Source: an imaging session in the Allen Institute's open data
# Deep in the visual cortex of a sprinting mouse, twenty cells fire when a pattern vanishes

About half a millimetre below the surface of this mouse's primary visual cortex lie twenty neurons that all but ignore a small patch of drifting stripes. They do little when it appears and little while it moves. When it disappears they fire together, and for half a second they produce more activity than the other 428 recorded cells combined. They do this mainly when the mouse is running.

Running amplified the rest of the circuit too, but unevenly, favouring rapidly flashed pictures over continuous motion. The amplification began before the wheel turned, was gone within three seconds of a stop, and faded in the deepest cells. All of this comes from one hour in one animal.

## The circuit and the experiment

Layer 4 of the primary visual cortex (V1) is the main recipient of signals from the visual thalamus. Layer 5, just beneath it, sends cortical output to the rest of the brain. This session, from the Allen Institute's V1 Deep Dive project, sampled excitatory neurons at six depths between 434 and 514 µm. That is probably the bottom of layer 4 and the top of layer 5, although no anatomical marker confirms it.

The cells carried the calcium indicator GCaMP6s and were imaged six times a second. "Activity" below is the rate of fresh brightening (fractional fluorescence change, ΔF/F, per second), a stand-in for firing that misses weak events. Many neurons showed through at several depths, so the 876 detected outlines amount to about 448 distinct cells, whose depths are approximate.

The mouse, a male of about 15 weeks, had no task. It saw drifting gratings for two seconds at a time, either filling the screen or confined to a 30° patch. It also saw spots and photographs that changed about three times a second, a 30-second film repeated 30 times, and five minutes of plain grey. Its habit of sprinting makes the session valuable. It ran 39% of the time, in 232 bouts with a median length of 5 s and a median peak speed of 58 cm/s, so every type of stimulus was seen many times both running and still.

The basic visual properties were ordinary. Activity rose within about 0.2 s of a grating's onset. Three quarters of the cells followed the film, half distinguished among 118 photographs, 45% were tuned to full-screen gratings, and 18% had a receptive field that spots could map. Film responses agreed as well across half an hour as between neighbouring repeats (median correlation 0.72 for both).

## 1. A small group responds to disappearance, and running gates it

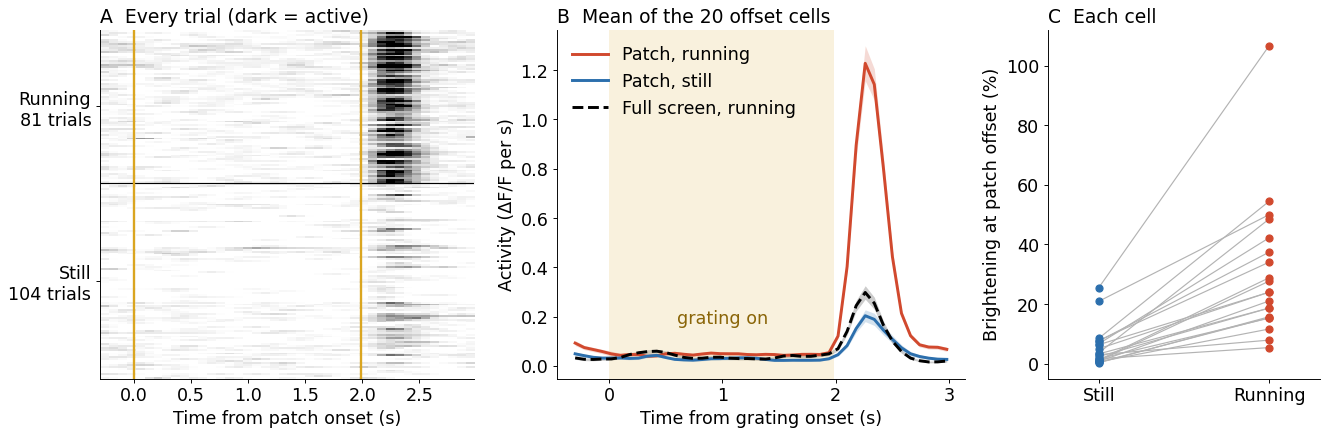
Twenty cells, 4.5% of the population and found at about 450 to 482 µm, responded when the patch vanished. Their fluorescence began to rise 100 to 150 ms later, and their activity reached 14 times its level during the grating. They supplied 5% of the population's activity while the patch was on and 58% just after it went off. Cells identified in one block of trials repeated the behaviour in the other, about 35 minutes apart (13 of 14 one way, 21 of 22 the other).

The signal said little about what had vanished, since none of the twenty was clearly tuned to the direction of the preceding motion. Size did matter. The end of a full-screen grating evoked only about a third as much, and a quarter as much during running. The few blank trials with the same timing evoked no burst, so the cells were not simply keeping the rhythm of the experiment. Nor were they devoted to disappearance. Nearly all followed the film, whose best moments drove them about as strongly, and most distinguished among the photographs.

Running increased the offset response 5.9-fold, whereas it increased ordinary responses to the patch 1.7-fold. On a typical running trial 12 of the 20 cells fired, and on a typical still trial 2 did. The median cell brightened by 24% during running and by 3% at rest, and all twenty changed in the same direction. The eye sat in a different position during running, and eye position did affect the response, but the difference was still 4.5-fold with the eye near its central position. Trials without a saccade gave the full response. These cells were unusually sensitive to running in general, which at least doubled their activity even on a grey screen.

The mechanism is a guess. The patch may inhibit these cells while also exciting them, so that they escape when the inhibition ends first. A response that only just reaches threshold would be very sensitive to a modest push from arousal. Alternatively, they may inherit a transient signal from the thalamus. A brief, unrecorded display flicker at the moment of removal cannot be excluded.

## 2. Running amplifies flashes more than continuous motion

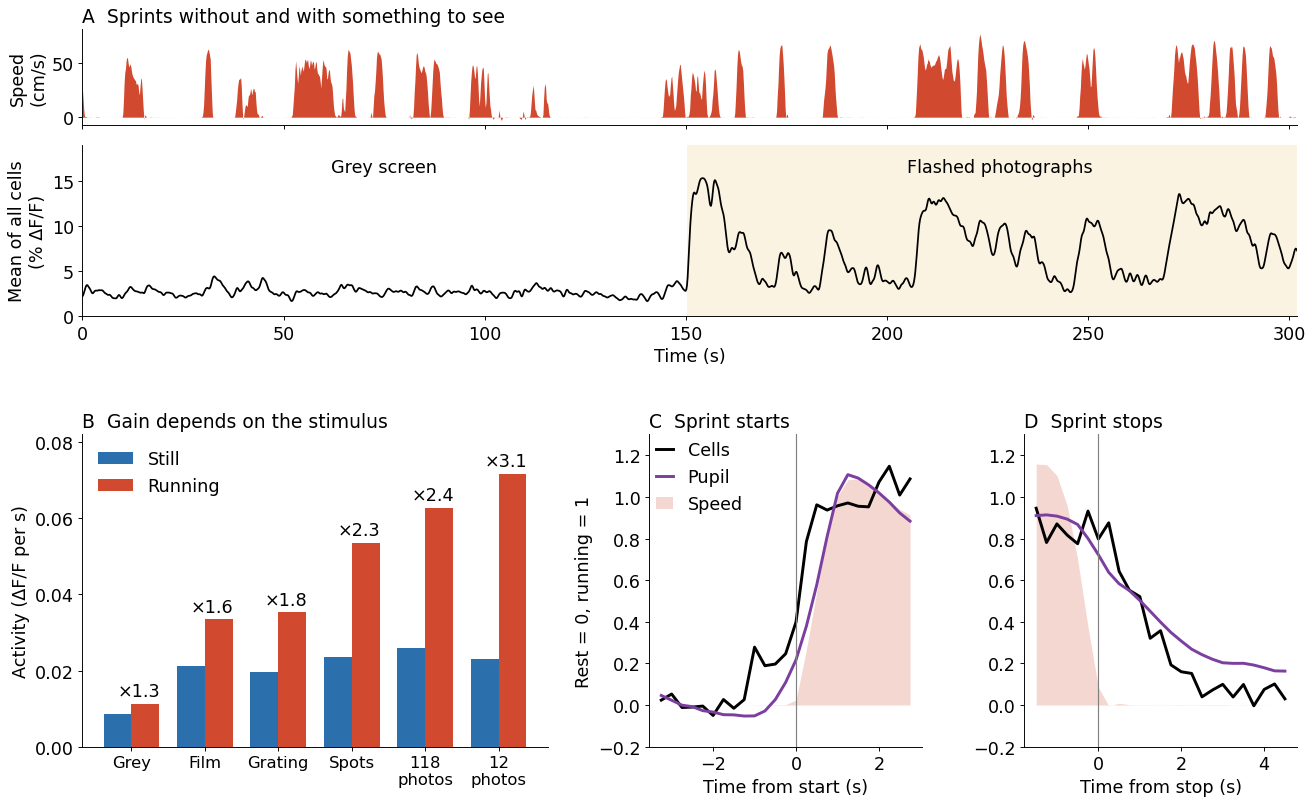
In the still mouse, every patterned stimulus produced about the same activity, between 0.020 and 0.026 ΔF/F per second per cell. Running pulled them apart (panel B). It multiplied activity by 1.6 during the film, 1.8 during gratings, 2.3 during flashed spots, and 2.4 and 3.1 during two sets of flashed photographs.

The difference held within single neurons. Among 98 cells active under both kinds of stimulus, the median gain was 3.0 for flashes and 2.1 for the film. It also held at matched running speed and matched eye position. The spots gave a gain of 2.3 in both of their blocks, about 20 minutes apart, which argues against slow drift.

The extra activity carried information. From a single presentation, the population identified which of 118 photographs was on the screen 58% of the time during running and 37% at rest, against a chance level under 1%. The photographs came in two fixed orders, which flatters both figures somewhat. For half-second segments of the film the improvement was smaller, from 62% to 72%.

Running did little to the population without something to see (panel A). Equally fast sprints in front of the grey screen raised a very low baseline 1.3-fold, adding less than a tenth of the activity they added during flashes. Movement of the brain under the microscope is therefore an unlikely source of the gain.

One result qualifies this picture. When running and still moments were compared at the same pupil size, running still raised activity about 1.5 to 2 times, but flashes lost their lead over gratings. Their extra gain may belong to the arousal that accompanies running.

Other work shows that excitatory cells in V1 respond to locomotion during visual stimulation but hardly at all in darkness (Pakan et al., 2016, eLife). It also shows that thalamic neurons follow faster stimuli better in alert mice (Reinhold et al., 2023, Journal of Neuroscience). A thalamus that passes rapid changes more faithfully could explain the preference for flashes and contribute to the gated offset response. That link is a guess. Flashes and film differ in more than their timing, and the abrupt onset of a grating gained only slightly more than its later drift (about 2.0 against 1.8).

## 3. The gain starts to build before a sprint and depends little on speed

Averaged over 122 starts from rest during visual stimulation, activity was already up by 27% in the last second before the wheel moved (panel C above). That is about a quarter of the eventual rise. The pupil began to widen only in the last half second. The cells reached nearly their full running level within about half a second of the start, while the mouse was still accelerating. After a stop, half of the extra activity was gone within about a second and all of it by 2.5 to 3 s, when the pupil still kept about a quarter of its dilation (panel D).

Speed mattered little, although slow speeds occurred mostly while the mouse was accelerating or braking. During gratings the gain was 1.8 both at 5 to 15 cm/s and above 45 cm/s. During flashes it grew only from 2.2 to 2.6, and during the film it fell slightly.

The eyes marked the same transitions. Of 592 saccades, 61% fell within 0.75 s of a start or stop, windows that covered only 20% of the time. During the film and gratings a saccade was followed by a brief rise in activity of about 20%. Saccades do not explain the early gain, however, because starts with no preceding saccade still showed a 22% rise.

This timing suggests a brain-state signal more than feedback from the legs, though small preparatory movements were not measured. Cholinergic and noradrenergic axons in cortex are known to become active before walking begins (Reimer et al., 2016, Nature Communications). Cholinergic axons in V1 report whether a mouse is running better than how fast. Stimulating them boosts responses in layer 5, though not in layers 2 and 3, without driving cells on its own (Yogesh and Keller, 2024, eLife). Acetylcholine is thus one candidate, but it was not measured here.

## 4. Enlarging a grating changes which cells respond and sharpens their tuning

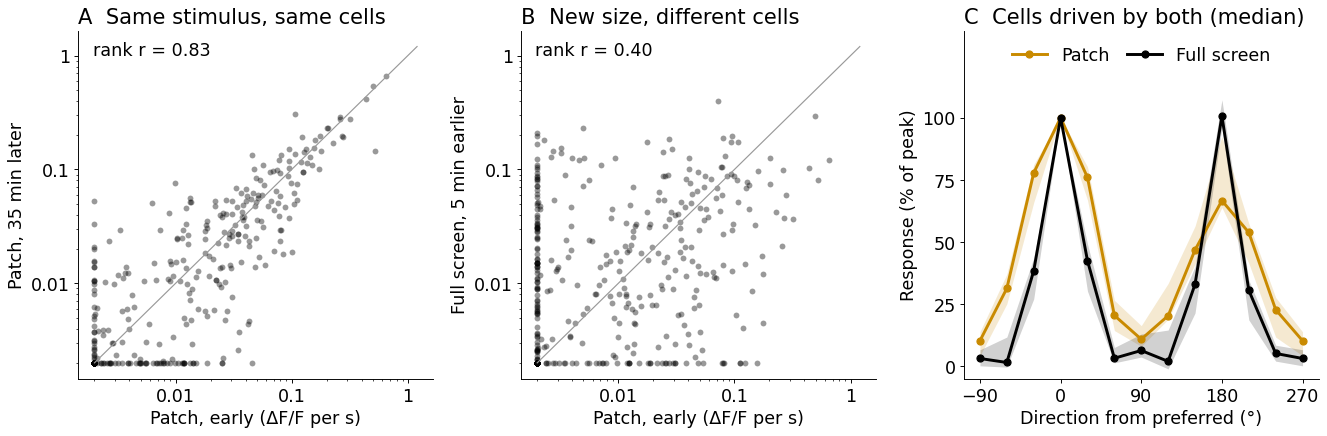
Large stimuli suppress most V1 neurons (Ayaz et al., 2013, Current Biology), so the full screen might have been expected to quieten this population. Total activity fell by only about 12%. What changed was the set of cells producing it. The ranking of cells by their response to the patch was stable over 35 minutes (rank correlation 0.83). It matched their ranking under the full screen, shown only five minutes earlier, much less well (0.40).

The patch drove 91 cells, the full screen drove 151, and 47 responded to both. Of the 195 driven by either, 47 responded at least twice as strongly to the patch and 109 at least twice as strongly to the full screen. Some of the latter probably had receptive fields that the patch missed. A further effect was outright suppression: full-screen gratings pushed 42 cells down to about a quarter of their grey-screen activity.

In cells driven by both sizes, the larger grating left the best response unchanged on average and narrowed the tuning around it in about seven cells out of ten. In the median cell, stripes 30° from the preferred orientation evoked about 75% of the peak response in the patch and 40% on the full screen (panel C). Stripes at right angles evoked little at either size, except in a minority of broadly tuned cells. With more cells responding, and more selectively, the population reported the correct one of six orientations on 88% of full-screen trials, against 55% of patch trials.

Inhibition recruited from the surround could raise the threshold that an input must cross. The patch also holds only one or two cycles of stripes and has an edge containing all orientations, which could broaden tuning by itself. Ayaz and colleagues found that running weakens surround suppression, but the patch-preferring cells here stayed strongly suppressed. Their full-screen activity was about 10% of their patch activity at rest and 12% during running.

## 5. The benefit of running runs out with depth

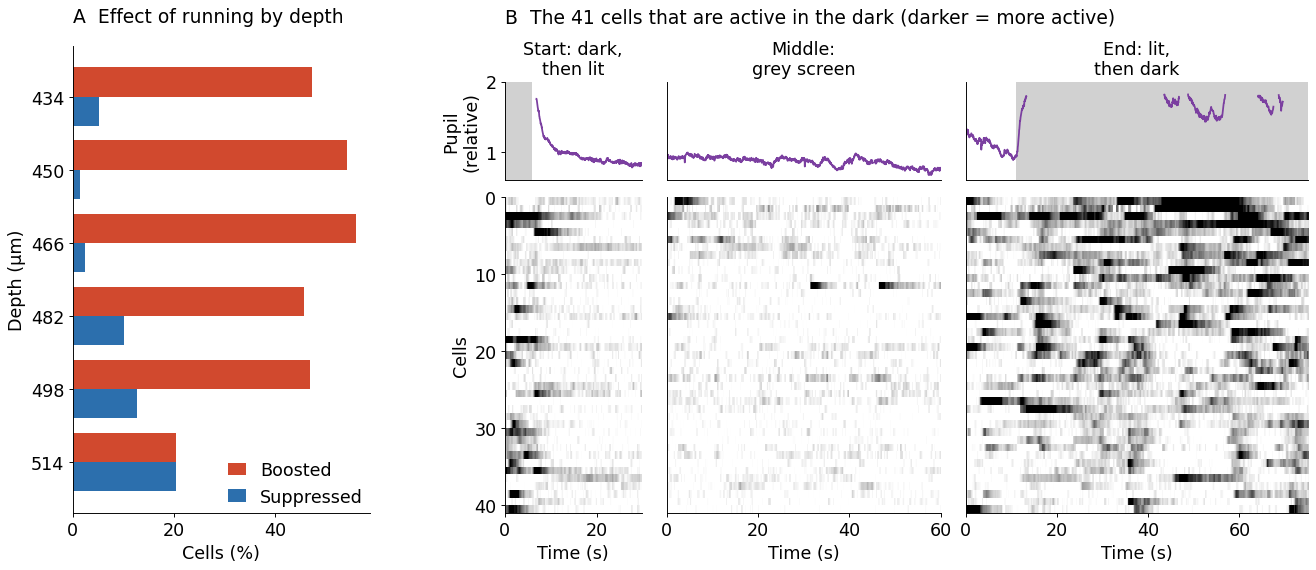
During visual stimulation, running reliably boosted 219 cells (49%) and suppressed 28 (6%). The suppressed cells fell to a median of one fifth of their resting activity. They were visual neurons, since 23 of them followed the film, but they responded best when the mouse was still.

They also lay deep (panel A). They made up 2% of the cells in the upper three planes and 14% in the lower three. At 514 µm, boosted and suppressed cells were equally common, nine of each among 44. Running multiplied total activity there by 0.9, compared with about 2 in the upper planes.

The change was largely confined to the dimmer half of the imaged field, which held most of the deepest cells. In that half the lower three planes had a gain of 0.8, whereas in the brighter half they kept a gain of 2. The upper planes doubled their activity in both halves. A layer boundary lying at a tilt to the imaging planes would give this pattern.

The exact count is uncertain. The surrounding mesh of axons and dendrites brightens during running, and removing too much of its glow can make a dim cell look suppressed. With no such correction only six cells qualified, five of them deep. Yet in all 28, large calcium transients were rarer during running even in the uncorrected signal, and the suppression held at matched eye position.

A plausible reading is that one side of the recording crosses from layer 4 into a layer 5 population that receives more inhibition during running. Somatostatin and parvalbumin interneurons could supply it, since in the layers above they become more active when a mouse runs during visual stimulation (Pakan et al., 2016). A simple cholinergic account fits less well here, since Yogesh and Keller found that acetylcholine enhances layer 5 responses.

## 6. A grey screen quietens the circuit, and darkness rouses a minority

During five minutes of grey, activity fell to about a third of its level in the film, and 51% of the cells produced no detectable event, compared with 19% during five minutes of film. Seventeen cells supplied half of the activity. This sparse activity bore little resemblance to vision. Among the 60 film-responsive cells active enough to compare, pairs that liked the same moments of the film were hardly more likely to fire together on grey (correlation 0.02). Pairs that shared trial-to-trial fluctuations during the film did tend, weakly, to share them on grey (0.16). Common input unrelated to the picture seems to carry over more than common tuning does.

The recording also holds an unplanned experiment. A few seconds after the last film, the pupil abruptly widened to more than 1.6 times its usual diameter and the background light fell. The screen had evidently gone dark, and imaging continued for two minutes. Most cells stayed quiet, but 41 (9%) became much more active than they had been on grey (panel B above), about sevenfold in moments not used to pick them out. They were still nearly as active a minute and a half later. Twenty of them were more active in the dark than during any type of stimulus, on average.

The first six seconds of the session, before the screen evidently lit up, offer an independent check. The same cells were then 21% above their baseline fluorescence, against 5% for the rest, and they subsided once the light came on. Their activity is therefore unlikely to reflect deterioration at the end of the hour.

Grey and darkness thus appear to be different conditions for this circuit. Steady light may hold these cells down, perhaps by suppressing sustained input from the retina's OFF pathway, which signals darkness. This is the least controlled finding: the darkness is inferred, and running was not recorded during it.

## What the session suggests

In this mouse, the probable border of layers 4 and 5 held a stable visual code whose strength changed from second to second. During sprints it became about twice as active and more informative, with the largest gain for rapidly flashed pictures. A small group then responded strongly to a disappearance that it largely let pass at rest, while a deeper minority fell quiet. Whether the offset cells and the running-suppressed cells are distinct cell types, and whether other mice have them in the same proportions, one session cannot say.

